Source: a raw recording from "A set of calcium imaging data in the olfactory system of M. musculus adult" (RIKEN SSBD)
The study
The authors use in vivo two-photon GCaMP imaging in adult mice to record sensory neurons, their axon terminals in glomeruli, and mitral/tufted cells, comparing activity during nasal airflow (natural breathing, artificial sniffing or continuous flow) and during odors at several dilutions.

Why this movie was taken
It is one of a series of short scans of the dorsal olfactory bulb in an anesthetized mouse, recording ongoing activity of mitral/tufted cell dendrites in glomeruli with GCaMP3 (brighter when calcium rises). No odor is listed; sniff times and the airflow condition are unknown. Both panels show the same 509 x 509 µm field, 1.99 µm per pixel. Left: fluorescence, fixed contrast, gamma 0.8, lightly smoothed. Right: dF/F against the whole-movie mean, 5 µm blur, offset not subtracted (black no change, red +12%, yellow +32%, white +60% or more, blue -10%, cyan -20%). There are only 3 frames, 0.429 s apart, from 0.0 to 0.9 s, so the baseline is the mean of these same frames. The scan is too slow to resolve sniffs; flicker or banding may be aliasing. No motion or bleaching correction.

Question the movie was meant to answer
Without a listed odor, does mitral/tufted dendrite fluorescence change over this short scan, and if so, where?

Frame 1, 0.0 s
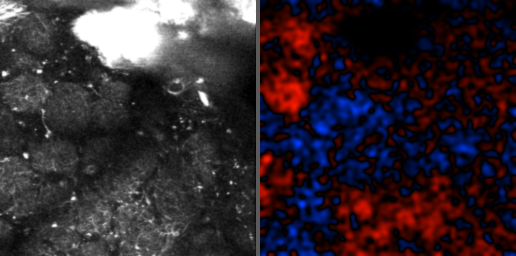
Each glomerulus here is a ball of neuropil in which the axons of sensory neurons expressing one odorant receptor type meet the apical dendritic tufts of their own mitral and tufted cells. GCaMP3 in those tufts reports calcium entering as sensory glutamate and dendritic spikes depolarise them, while local interneurons shape the drive by inhibition. In other work, rhythmic airflow without odor locks sensory neurons to breathing, partly by mechanosensation, and mitral and tufted cells follow it at different phases (PMC7378796). The scan therefore asks whether neighbouring glomeruli fluctuate together or separately when no odor is listed.

The tufts already hold unequal calcium relative to their own brief average. One rounded glomerulus with visible dendritic branches sits about 12% above its mean, with its border matching the glomerular outline. A second glomerulus, across a cell-dotted gap and away from the pale pair, is about 11% above, and the fibrous dendritic neuropil farther off is patchily raised by about 5%. The two paler glomeruli beside the branched one sit 3-5% below theirs. The branched glomerulus and the pale pair lie on the same scan lines, so they are sampled almost together; their difference favours separate mitral/tufted groups at different points of ongoing activity, probably tied to breathing. However, the average includes this frame and only two others, so "high" could simply mean these cells are lower later. The weak speckle between glomeruli is probably noise.

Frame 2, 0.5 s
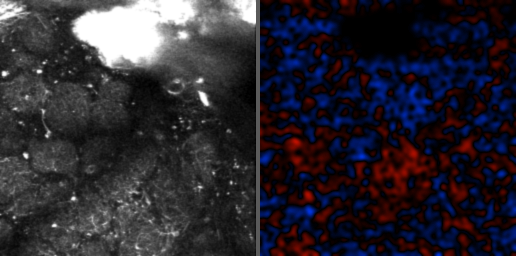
Over this interval the tufts change by glomerulus, not as one sheet. The branched glomerulus that began high loses its raised calcium and now sits about 2% below its mean, its neuropil dimmer in the fluorescence too; the second high glomerulus drops the same way. Less excitatory drive, with calcium being pumped out and GCaMP3 releasing what it had bound, could explain the lower calcium, and local inhibition could add to it. But this need not be one continuous fall: in faster scans of the same series, active glomeruli rise and fall about 2.7-2.8 times a second, within the 2-4 Hz breathing range of anesthetized rodents (PMC7378796). At that pace, more than a full cycle would pass between these two frames.

Meanwhile, a rounded glomerulus nearer the fibrous neuropil goes from about 4% below its mean to 3% above it, while its immediate neighbour stays below. These two lie on the same scan lines, so the split favours different input or timing in separate mitral/tufted groups. The fibrous neuropil farther away has lost most of its raised patches, and a dimmer area beside it has risen.

The broad low and high bands across the field are less convincing: they are weak, and rows scanned at different moments can catch different phases of breathing. Sideways tissue movement is negligible.

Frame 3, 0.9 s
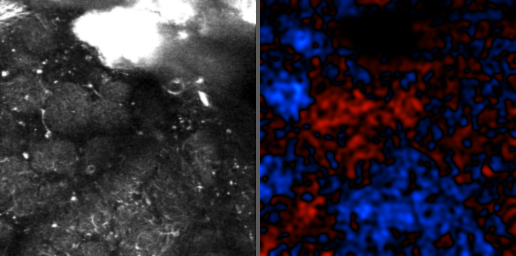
The glomeruli diverge further. The branched glomerulus is now about 10% below its mean, roughly a fifth dimmer than at the start, and the second initially high glomerulus is down nearly as far. Each frame is lower than the last, yet this cannot be read as one slow recovery. If these tufts follow the roughly 2.7 Hz rhythm seen in the faster scans, each frame catches a slightly later phase of a new cycle, and such sampling can turn a fast oscillation into an apparent slow fall. Recovery from earlier activity remains an alternative.

The two paler glomeruli beside it move the other way, from below their means to 5-6% above, and look brighter in the fluorescence. The lagging neighbour from the last interval also rises, as the glomerulus next to it returns to about its mean. The branched glomerulus and the pale pair share scan lines, so scan order alone cannot produce their opposite changes; different input or timing in separate mitral/tufted groups is more likely, possibly paced by breathing.

The fibrous neuropil drops about 5% below its mean while a small glomerulus on overlapping scan lines rises, and the dim area beside the fibrous neuropil reverses its rise. The rise around the paler pair spills into dark tissue beyond them, where out-of-focus neuropil probably contributes. The fine dendritic pattern stays in place, which argues against a large focal shift but not a small one. Tuft fluorescence does change without a listed odor, but three frames cannot establish a rhythm or its cause.

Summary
In each glomerulus, mitral and tufted dendrites receive glutamate from sensory axons sharing one odorant receptor, while local interneurons restrain them. GCaMP3 reports the resulting calcium. At 0.0 s the branched glomerulus, a second glomerulus across a gap from it and the fibrous dendritic neuropil were above their short averages, while the two paler glomeruli were below. By 0.5 s the branched and second glomeruli were slightly below their means, and much of the fibrous neuropil's rise had gone. A rounded glomerulus nearer that neuropil had risen, but its neighbour had not. At 0.9 s the branched and second glomeruli and the fibrous neuropil were clearly low, while the pale pair and the lagging neighbour were raised. Separate mitral/tufted groups thus probably followed different time courses, as expected if each has its own sensory input and inhibition. In faster scans of the same series, active glomeruli oscillate at about 2.7-2.8 Hz, within the breathing range of anesthetized rodents (PMC7378796). These frames, 0.43 s apart, may therefore be snapshots of successive cycles, so the apparent slow falls and rises need not be slow. Breathing as the pacemaker is still a guess here. Each baseline includes the frames being judged, so high and low are only relative.

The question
Partly answered. Dendritic fluorescence does change without a listed odor. The clearest evidence compares 0.0 and 0.9 s: the branched glomerulus goes from about 12% above its mean to 10% below, and the pale pair moves the opposite way, from 3-5% below to 5-6% above. At 0.5 s the branched glomerulus is between its extremes and two neighbouring glomeruli differ. The second glomerulus and the fibrous neuropil also fall. Borders matching glomeruli favour neural activity, and opposite changes on shared scan lines cannot come from scan order alone. Sideways tissue movement is negligible. Diffuse spillover beyond the pale pair leaves room for out-of-focus neuropil, the weak broad bands for scan timing, and a small focal shift is not excluded. The faster scans also start several percent bright and then fade, so a similar start-up fade could add to the falls here, though not to the rises. Three frames cannot show a rhythm, link it to sniffing, or exclude an unlisted stimulus.

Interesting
1. Branched tufts do not behave as one class. The branched glomerulus falls, but another glomerulus with visible dendrites, at the far side of the fibrous neuropil, rises slightly, and the second falling glomerulus looks fairly smooth. Sensory input may therefore set timing more than visible tuft texture. The branched glomerulus keeps its branch detail as its neuropil dims, which makes a large focal shift unlikely. Low confidence. Test with fast volumetric imaging and a calcium-insensitive red marker.

2. The second glomerulus near the branched one, away from the pale pair, goes from about 11% above its mean to 9% below, almost matching it. The two might share airflow-sensitive input or lateral circuitry. Moderate confidence in the shared change, low in the cause, since three frames could match by chance. Test with longer, faster recordings alongside respiration, then by blocking the nostril or controlling airflow.

3. A small ring-shaped profile beside the lagging glomerulus resembles a cell body with GCaMP3 excluded from its nucleus, possibly an external tufted cell. A healthy sensor is usually nuclear-excluded, whereas filled nuclei suggest overexpression. Low confidence, since a vessel or curved dendrite could look similar. Test with a depth stack, a vessel dye and post hoc cell markers.

